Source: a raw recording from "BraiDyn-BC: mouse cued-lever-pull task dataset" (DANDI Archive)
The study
Water-restricted, head-fixed mice were imaged over 15 sessions while learning to pull a lever with the right forelimb within 1 s of a tone and hold it for a water drop. The collection links cortex-wide activity to movement and learning; this excerpt was not chosen for what it shows.

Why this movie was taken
Training day 12 of 15, awake female VGluT1-Cre::Ai162, 149 days old. Wide-field view of dorsal cortex through intact skull; olfactory bulbs top, visual cortex bottom, left hemisphere left. GCaMP6s in excitatory neurons reports population calcium, not single cells. Left: blue-excited fluorescence, fixed contrast. Right: blue minus violet dF/F (brighter = more active; some vessel signal remains), against each pixel's 25th percentile in this clip, -4.2% (black) to +27.4% (white). 0-59.4 s, 199 frames, 9 raw frames averaged each (about 0.3 s); no spatial scale. Tones (0.2 s): successful pull 8.3, 14.1, 21.7, 53.3 s; too short a pull 3.9, 27.5, 39.2, 48.4 s; missed 34.2, 43.8 s. Water: 8.7, 14.4, 22.0, 53.7 s. Pulls outside trials: 0.0, 17.9, 30.2, 58.9 s. Licks accompany most pulls, also 24.3-24.8 s.

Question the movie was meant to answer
How does activity across dorsal cortex vary with tones, pulls, licking, water and body movement, and does it differ between rewarded, too-short and missed trials?

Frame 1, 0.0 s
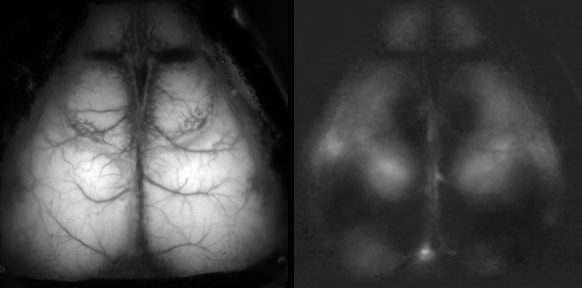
Excitatory neurons across the dorsal cortex carry GCaMP6s, so each patch of fluorescence sums calcium in many cell bodies, dendrites and axons, and reports spiking with a lag and slow decay. Motor cortex lies toward the front, somatosensory cortex behind and lateral to it, retrosplenial cortex along the posterior midline and visual cortex at the back; callosal and thalamic connections often make the two hemispheres rise together. The trained, thirsty mouse must turn a tone into a right-forelimb pull, a movement controlled mainly by the left hemisphere. The recording can test whether cortical activity follows the cue, the action, licking or reward.

At this moment the mouse pulls outside a trial, and the cortex is already regionally active. Both hemispheres show strong patches in what is probably limb and trunk somatosensory cortex, more compact and brighter on the left. A lateral left focus may be orofacial cortex, and anterolateral cortex is moderately raised, while medial frontal and posterior medial cortex stay low. This pattern fits movement and the touch and proprioception it generates, but one frame cannot separate the pull from licking or posture, or show when activity began. The bright midline sinus and its posterior junction are probably residual vascular signal.

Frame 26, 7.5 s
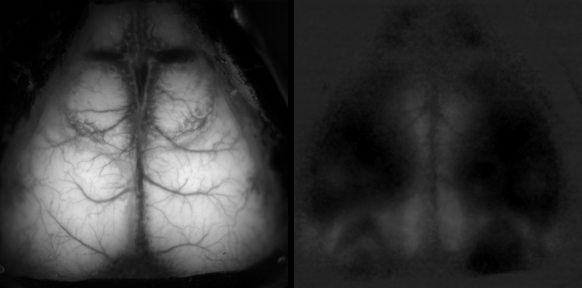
The cortex passes through two movement-like somatosensory episodes, separated by a visual one, then enters a quiet state before the next tone. After the pull at 0.0 s, the limb and trunk areas stay strong in both hemispheres at 1.2 s, and the earlier left bias is gone, so this activity probably reflects whole-body movement and bilateral sensory feedback more than right-forelimb control alone. It weakens by 2.4 s.

At 3.6 s both visual cortices flare to about 21% while somatosensory cortex is dim. This falls at or just before the 3.9 s tone, so it is unlikely to be a tone response; a visual stimulus, eye movement or arousal could explain it. By 5.1 s, after the too-short pull, the bilateral limb pattern has returned.

Limb activity then collapses by 6.3 s. A brief posterior flare follows at 6.6 s, far stronger in right visual cortex, with no tone, pull or lick to drive it, and it fades by 7.2 s. At 7.5 s lateral sensorimotor cortex lies below baseline while medial frontal and retrosplenial cortex are slightly raised, reversing the movement pattern. Such medial activity is known from quiet rest, which fits the low body movement recorded from 6 to 8 s (0.3 of the session average), though delayed blood-volume changes may deepen the lateral dip.

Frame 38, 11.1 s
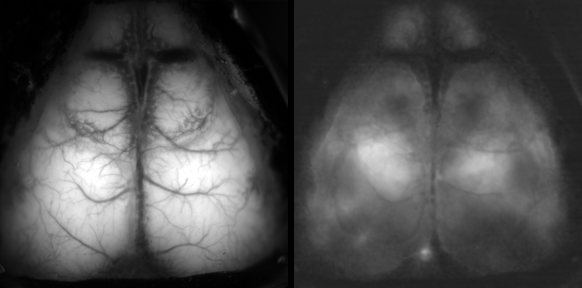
The cortex leaves its quiet state and enters a prolonged sensorimotor response that outlasts the first rewarded pull. By 8.1 s, around tone onset, the medial rest-like pattern has gone and limb areas are faintly raised, but they are back at or below baseline by 8.4 s, so this flicker cannot be assigned to the tone. Limb and anterolateral cortex are still only modestly active at water delivery (8.7 s), but both rise strongly by 9.3 s while medial frontal and posterior cortex stay low. The timing fits limb feedback from the pull (8.6-9.5 s) plus licking and drinking (to 10.7 s), with GCaMP6s lag; reward itself cannot be separated from these movements.

Anterolateral activity then fades more than limb activity. At 10.5 s posteromedial cortex drops sharply, deepest on the left, and by 11.1 s nearly all dorsal cortex rises, with limb areas strongest and left-biased. This second surge comes over 2 s after water and as licking ends, so the tone or pull is an unlikely cause. Body movement from 10 to 12 s averages slightly below the session mean, so arousal or a short, local movement is more likely than vigorous whole-body movement. The brief dip may be suppression or a synchronous network silence; it is as deep in raw fluorescence, so the blood correction does not create it.

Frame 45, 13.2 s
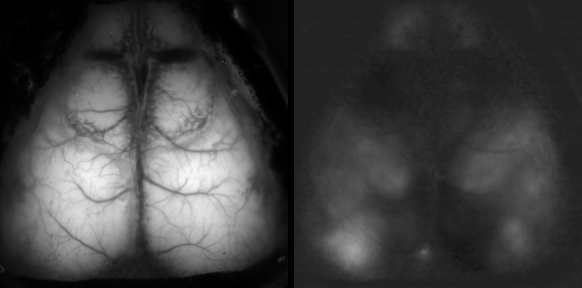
The broad surge ends and the cortex breaks into separate regional activities, with no tone, pull or water in this interval. Frontal and limb signals fall steeply from 11.4 to 12.0 s, a pace compatible with a sharp drop in spiking followed by GCaMP6s decay. The left limb patch fades most in its anterolateral, probably forelimb, part, leaving a posteromedial, probably hindlimb and trunk, remnant. Its left bias disappears while right limb and lateral somatosensory cortex stay moderately active, so posture, hindlimb or whisker feedback is more likely than lasting right-forelimb drive. Frontal cortex continues down to a dim state.

Visual cortex follows its own course: a left patch strengthens at 12.0-12.6 s, fades at 12.9 s, then both sides flare at 13.2 s, more strongly on the left. This comes 0.9 s before the next tone, so the tone cannot have caused it. Like the 3.6 s episode, it probably reflects visual input, eye movement or spontaneous activity, which these frames cannot separate.

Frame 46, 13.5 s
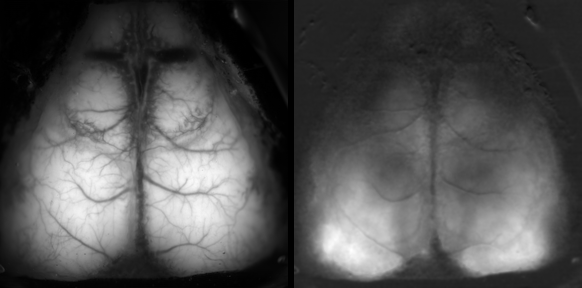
The posterior cortex erupts within one 0.3 s step, so the visual flare at 13.2 s was only the start of a much larger event. Both visual cortices jump to 22-24% out to their posterior and lateral borders, and the rise extends into neighbouring, probably higher visual and parietal, cortex. Retrosplenial cortex rises about half as much and medial frontal cortex less, while anterolateral frontal cortex stays dim. The left lead at 13.2 s has largely evened out.

Limb somatosensory cortex takes little part: its bilateral patches stay near 6%, where they were at 13.2 s, and only look like dim islands because the cortex around them has brightened. This argues against limb feedback as the driver. The next tone is still 0.6 s away, so the tone cannot be the cause either. A visual input, eye opening or movement, or a spontaneous posterior wave is more likely. Vessel outlines and relief at the skull edge suggest slight brain motion or blood-signal error, which may exaggerate the weak medial rise but hardly explains the strong, regional visual response.

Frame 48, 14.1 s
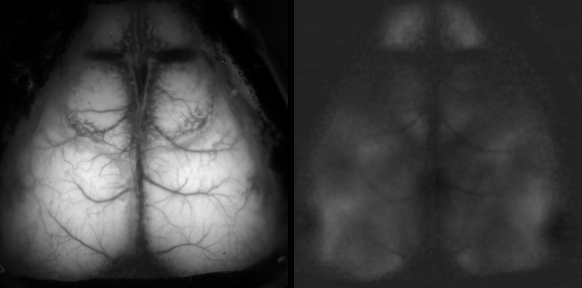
The posterior wave shuts down almost as fast as it began, and the olfactory bulbs become active as it ends. Visual cortex falls from about 23% to 13% by 13.8 s and to 3-4% at 14.1 s, and retrosplenial cortex falls with it to about 2%. Only a thin strip along the midline is at baseline. Raw fluorescence dims in parallel, so correction alone does not create the drop. Other GCaMP6s mice show half-decay times of roughly 0.4-0.5 s after visual responses [PMC4177405]; a fall this fast therefore suggests that spiking stopped abruptly, perhaps through inhibition or loss of the driving input, though blood volume may steepen it. Weak activity lingers along the posterolateral border, stronger on the right.

Both olfactory bulbs rise at 13.8 s and more at 14.1 s, probably in mitral and tufted cells. Sniffing, an odour or arousal could drive this; its onset precedes the tone, so the cue did not start it. A faint focus near the left forelimb area at 14.1 s is too weak, and too close to tone onset, to call a pull response.

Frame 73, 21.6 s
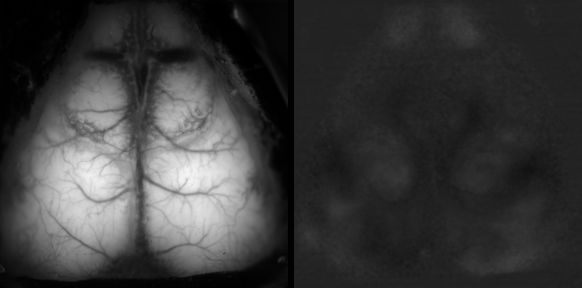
The cortex repeats its rewarded-trial pattern, then switches from sensorimotor to posterior activity before the next tone. By 15.3 s, 0.9 s after water, limb and anterolateral cortex are active in both hemispheres while medial frontal and posterior cortex are low, as after the first reward. This supports a shared pull, licking and drinking response. At 16.5 s the left limb activity contracts to a compact focus and posterior cortex sinks further, perhaps through suppression or blood volume, since the midline sinus is also bright.

Limb activity climbs again from 17.4 s and is broad at 18.0 s, so it starts before the 17.9 s pull and cannot be feedback from that pull alone. It is stronger and nearly symmetric at 19.2 s, just after licking (17.8-18.8 s), and the olfactory bulbs rise too. Body movement is about average here, so posture and licking fit better than vigorous whole-body movement.

From 20.1 s visual cortex flares on both sides, peaking at 20.4 s as medial cortex rises and limb cortex dims. This flare starts 1.6 s before its tone and probably marks a change in visual input or behavioural state. Lateral cortex then sinks below baseline by 21.0 s, and nearly everything is back near baseline at 21.6 s.

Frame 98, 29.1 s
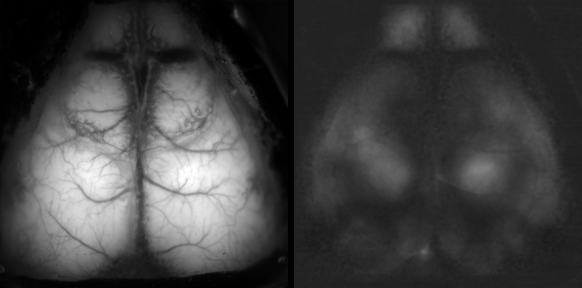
The sensorimotor cortex responds to a rewarded pull, gives way to a visual flare, then responds almost as strongly to a too-short pull. At 22.8 s, 0.8 s after water, limb and anterolateral cortex are strongly active on both sides. The left limb area leads, as expected for a right-forelimb pull, while two medial frontal patches stay low. Limb activity sags by 24.3 s and recovers with the 24.3-24.8 s licks. By 25.2 s it has contracted to compact, probably hindlimb and trunk, foci with anterolateral cortex still raised, fitting posture plus orofacial movement.

At 25.5 s both visual cortices flare within one 0.3 s step. They reach about 18% at 25.8 s, with smaller lateral, probably whisker, and medial frontal patches, and are back at baseline by 26.4 s. Limb activity falls meanwhile, and the tone is still 2 s away, so neither limb feedback nor the cue is a likely driver. By 26.7 s lateral cortex is below baseline and retrosplenial cortex relatively raised, repeating the 7.5 s rest-like state.

Limb activity returns in both hemispheres by 27.9 s with the 27.7-28.3 s pull and peaks near 12%, as after the rewarded pull. Anterolateral cortex rises somewhat less, which fits the shorter licking. At 29.1 s the right focus is brighter, a small left, probably forelimb, focus persists and the olfactory bulbs rise, suggesting continued body movement and perhaps sniffing.

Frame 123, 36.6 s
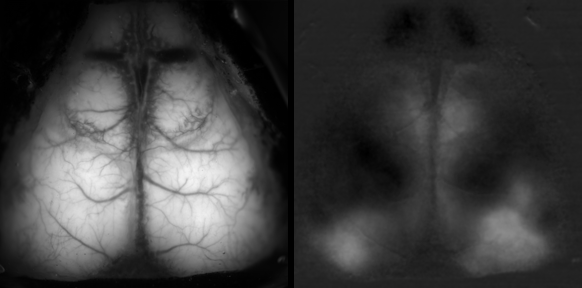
The cortex leaves its movement pattern and swings between posterior flares and near-silence, with limb cortex low throughout, including around the missed tone at 34.2 s. At 30.0 s visual, parietal and retrosplenial cortex erupt within one 0.3 s step, visual cortex to about 16%, and by 30.3 s medial frontal cortex and the posterior borders are raised around dim limb areas. The lever pull at 30.2 s falls at or after this onset, so it is not the likely cause. By 31.5 s over nine tenths of dorsal cortex is below baseline, except posterolateral visual patches. Unlike the 17.9 s pull, this one brings no limb response. No licks were recorded and body movement is low (0.3 of average), so a slight lever movement alone may not engage limb cortex.

Visual cortex recovers weakly by 33.0 s and flares on both sides at 34.2 s, in the same sample as the tone, peaking near 20% at 34.5 s. Timing alone cannot exclude a tone response, but similar flares arise without tones. By 35.4 s the cortex is silent again. From 35.7 s compact visual patches return and peak at 36.3 s, and medial frontal cortex is highest at 36.6 s, while the olfactory bulbs sink below baseline.

These swings resemble the synchronous fluctuations known from quiet, low-arousal wakefulness, and disengagement may explain the miss. Blood volume could deepen the troughs. A flare 2.9 s before the next tone makes cue anticipation a less likely cause of these posterior events.

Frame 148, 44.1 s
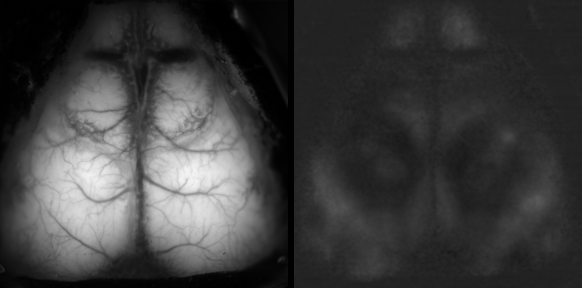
The cortex switches from visual to sensorimotor activity around a too-short pull, showing that water is not needed for a strong movement response. Visual cortex fades to about 6% by 37.2 s, then flares again on both sides at 37.5-37.8 s, to about 21%, while limb cortex sinks below baseline. Nearly everything is quiet at 39.0 s, and only a weak visual rise accompanies the 39.2 s tone. By 40.2 s limb and anterolateral cortex are strongly active on both sides, larger on the left, with medial frontal patches low, much as after rewarded pulls. The left bias fits a right-forelimb pull; licking may add the anterolateral part. Limb activity peaks near 15%, above the 10% and 12% after the two previous rewarded pulls, so its size does not follow reward.

By 41.7 s frontal cortex and the right retrosplenial midline are below baseline, perhaps through suppression or blood volume, while patchy activity appears in left visual cortex. It shifts to right visual and lateral cortex by 42.6 s.

At 44.1 s, 0.3 s after the missed tone, olfactory bulbs and lateral cortical bands are modestly raised. Whisking, sniffing or sound could contribute, but the right lateral rise had begun well before the tone. Limb cortex shows only a faint left focus, though a later response remains possible.

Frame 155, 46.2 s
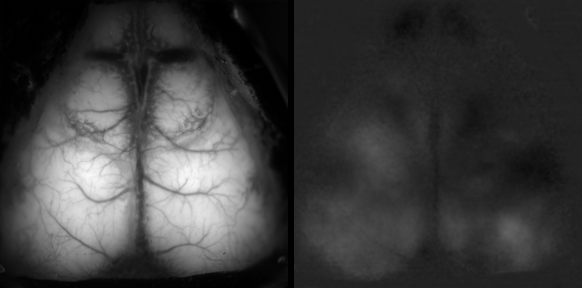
The cortex misses the tone without mounting a limb response, and activity instead passes from visual to medial to left sensorimotor areas. The faint left limb focus fades, and both limb areas sink below baseline by 45.0 s, settling the question left open at 44.1 s. Visual cortex flares meanwhile, left-led at 44.7-45.0 s. Coming about 1 s after a tone rather than before one, this flare further weakens cue anticipation as the general cause of these events.

By 45.6 s visual activity has faded and retrosplenial and medial frontal cortex rise together along the midline. Activity then spreads across the left hemisphere and contracts by 46.2 s to a weak left limb patch and a right visual focus. No pull is logged here, so a small unrecorded movement or spontaneous activity could explain the limb patch. The order resembles a posterior-to-anterior wave known from quiet wakefulness, but separate regional events are possible.

The olfactory bulbs fall from raised to well below baseline by 45.6 s, then partly recover, perhaps as sniffing stops, with blood volume possibly deepening the dip.

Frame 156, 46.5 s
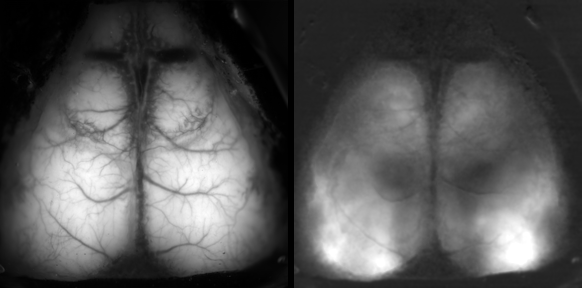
The posterior cortex erupts again within one 0.3 s step, as at 13.5 s, with near-simultaneous strong activity, about 25%, in both visual cortices. The weak right visual focus at 46.2 s, which I described as a remnant, now looks more like the start of this event, because the strongest right-sided response covers the same site. Activity reaches the posterior border and runs forward along lateral cortex, probably through higher visual and temporal areas. Medial frontal and retrosplenial cortex both rise moderately, to 10-12%.

The limb areas rise by only about 5 percentage points, so they appear as dim islands within the brighter surround, and the left limb patch no longer stands out. The event is therefore not centred on limb feedback. The olfactory bulbs only return to near baseline.

Blood volume changes too slowly to explain such a rise; synchronous spiking is more likely, perhaps from visual input, eye movement or a spontaneous wave. It comes 2.7 s after the missed tone and 1.9 s before the next, so neither is a likely trigger.

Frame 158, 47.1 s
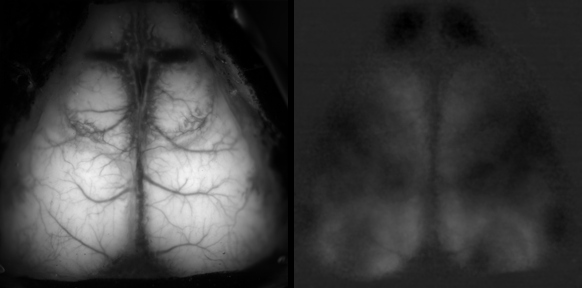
The posterior event collapses within 0.6 s, and the cortex returns toward its rest-like pattern. Both visual cortices lose much of their signal by 46.8 s and are only weakly raised at 47.1 s, when raw fluorescence has dimmed too. This is fast even for GCaMP6s population signals, so spiking probably stopped abruptly across the network, with blood volume perhaps steepening the fall.

The shutdown is uneven. Inside visual cortex a central, probably primary visual, zone falls lowest, leaving a faint rim in what may be higher visual and retrosplenial cortex. Lateral sensorimotor cortex drops below baseline while medial frontal cortex stays slightly raised, and the limb areas, no longer distinct islands, show no movement response.

The olfactory bulbs plunge well below baseline only at 47.1 s. They rose as the 13.5 s event ended, so bulb activity is not tied to these waves in a fixed way; reduced sniffing or a blood-volume change could explain the dip. The next tone is still 1.3 s away.

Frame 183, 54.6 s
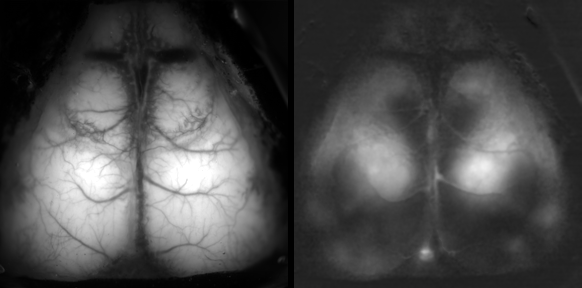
The cortex runs through two sensorimotor responses with a posterior event between them, giving a nearly delay-matched comparison of a too-short and a rewarded pull. Around the 48.4 s tone, activity is weak and diffuse, slightly higher in left sensorimotor cortex. By 49.5 s limb and anterolateral cortex are strongly active on both sides, left-led, fitting a right-forelimb pull plus the recorded licking. Only faint limb and visual patches remain at 51.0 s.

Visual cortex flares by 52.2 s, larger on the right, with medial cortex raised and limb areas dim. This again precedes its tone, by 1.1 s. At 53.4 s just over half of the cortex is below baseline, except faint limb foci and anterolateral bands.

By 54.6 s, 0.9 s after water, the same areas respond, but the right limb patch is now brightest, in raw fluorescence too. Posture or left-limb feedback probably adds to the pull, so left bias is not a reliable pull signature. The two outcomes share a map, and the left limb area peaks at about the same level in both. The extra right-sided signal after water comes with a longer pull (1.7 against 0.7 s), longer licking and more than twice the body movement, so it need not reflect reward.

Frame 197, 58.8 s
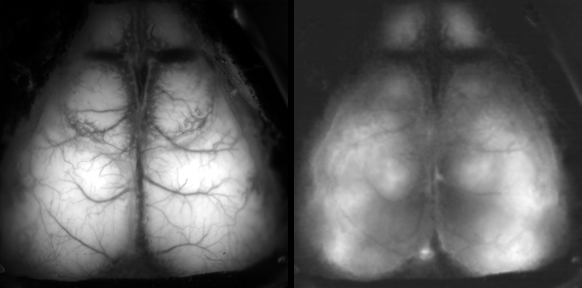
The cortex carries its rewarded-trial response into a state where sensorimotor and visual areas are active together, rather than alternating as they mostly did before. The limb response persists at 55.2 s, and by 56.1 s the left limb area has become the stronger one, 2.4 s after water, so the side bias shifts within one episode and probably follows ongoing movement or posture. The olfactory bulbs rise at the same time and peak near 56.7 s, when right visual cortex also strengthens.

Frontal cortex returns to baseline by 57.3 s and limb activity falls by half or more, though the left limb focus persists. The bulbs fall too, from about 11% to 5%, so bulbs and cortex rise and decline together here, as shared arousal or sniffing would produce. Right visual cortex turns up again at 57.6 s and leads a second surge by 58.2 s, and by 58.8 s activity fills both visual cortices and the lateral, probably whisker, somatosensory cortex, with limb foci smaller and posteromedial cortex lower. This surge began before the 58.9 s pull and without a tone or licking. Arousal with whisking and sniffing, which are often coupled in rodents, is a likely cause; preparation for the pull could contribute.

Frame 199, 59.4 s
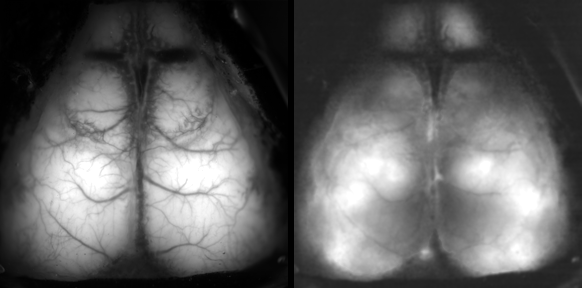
The cortex adds a limb response to the surge already under way, so the pull at 58.9 s now shows in sensory areas without any tone or water. By 59.1 s both limb areas brighten sharply, and compact lateral patches, probably whisker somatosensory cortex, peak over a wider area on the right. By 59.4 s the whisker patches and visual cortex have eased slightly, while limb activity persists and the left side keeps a bright anterolateral, probably forelimb, focus. This order fits whisking and arousal around the pull, joined by limb feedback. The right limb area is also strong, so posture or the other limbs probably contribute; no licks accompany this pull, so licking is not needed. Posteromedial cortex stays low and frontal cortex only modestly raised.

The olfactory bulbs diverge at 59.1 s: the left dims from 8% to 5% while the right climbs from 9% to 13%, so shared sniffing drive cannot be the whole explanation.

Across the clip, limb activity tracks body movement more consistently than tone or reward; its 2 s averages correlate with the load sensor at about r = 0.75. Visual flares occur mostly in stiller periods and often fall before tones, but without a fixed delay.

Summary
Excitatory neurons in dorsal cortex work as regional networks, often coordinated across the hemispheres, and this cortex moved mainly between three states. Around most pulls and licking, limb somatosensory and anterolateral cortex rose on both sides while medial frontal and posteromedial cortex usually stayed low (0.0, 9.3, 15.3, 22.8, 40.2, 49.5, 54.6 s). This probably combines motor drive, limb and orofacial feedback and whole-body movement. In quieter periods, lateral sensorimotor cortex sank below baseline while medial cortex stayed relatively raised (7.5, 26.7, 47.4 s), or nearly all cortex fell silent (31.5, 35.4 s). The third state was a visual-posterior flare with little limb activity, peaking at 3.6, 13.5, 20.4, 25.8, 30.0, 34.5, 36.3, 37.8, 45.0, 46.5 and 52.2 s. Most flares rose within 0.3-0.6 s to 15-25% and were nearly gone about 0.6-0.9 s after their peak; those at 13.5, 30.0 and 46.5 s spread most widely. Near the end, from 58.2 s, visual, whisker and limb areas became active together around an untimed pull, probably with arousal. Slow blood-volume error may deepen some of the troughs.

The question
Partly answered. Limb and anterolateral activity followed movement. Mean limb signal peaked at about 10-19% after rewarded pulls, 11-17% after too-short pulls and 1-3% after missed tones, so rewarded and too-short trials share a map and overlap in size, and no reward-specific signal can be claimed. Over 2 s blocks, limb activity correlated with the body-movement sensor (r about 0.75), and a day-5 clip of this mouse agreed (r = 0.86). A clip of another mouse did not show this in roughly matched regions, so it may not generalise. The lever pull alone was not enough: at 30.2 s, with no licks and little body movement, limb cortex stayed near baseline (2%), whereas the 17.9 s pull with licking gave 14% and the 58.9 s pull, without licks but with strong movement, gave over 20% on top of a surge already under way. Averaged over the ten tones, visual and medial frontal cortex showed no clear step at tone onset, though 0.3 s averaging could hide a brief response and auditory cortex is barely in view. Pulling, licking, drinking and posture overlap, and two misses are few. Left bias was inconsistent, so it does not isolate the right forelimb.

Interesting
1. Posterior eruptions with little limb involvement (13.5, 30.0, 46.5 s). The limb areas stay as dim islands while the surrounding cortex rises. The signal is present in raw fluorescence, so blood correction does not create it. It could be visual input, a blink or eye movement, or a spontaneous wave. Abnormal epileptiform events occur in some GCaMP6 lines, but they are typically absent from visual cortex [PMC5604087], so this is a less likely explanation. I am confident of the pattern, not the cause. Pupil and eyelid video, recordings in darkness and electrophysiology would separate these.

2. Visual flares often precede tones: 7 of 10 tones follow a flare within 2 s, against about 4 expected when flare times are shifted at random. Others do not fit (30.0 s is 4.2 s early, 34.2 s falls with the tone, 45.0 s follows one). They may mark stillness rather than anticipation, particularly if trials begin only when the lever is still; flares were larger when body movement was low. Low confidence from one minute; compare flare rates across the session with shuffled tone times, matched for movement.

3. The olfactory bulbs are partly independent of cortex: below baseline at 36.6 and 45.6 s while visual or medial cortex is active, and at 59.1 s the right bulb brightens as the left dims. At 56-57 s they instead rose and fell with cortex. Sniffing or one-sided nasal airflow could contribute. Moderate confidence in the dissociation, low in the cause; record respiration and airflow in each nostril, with a calcium-insensitive fluorescence control.

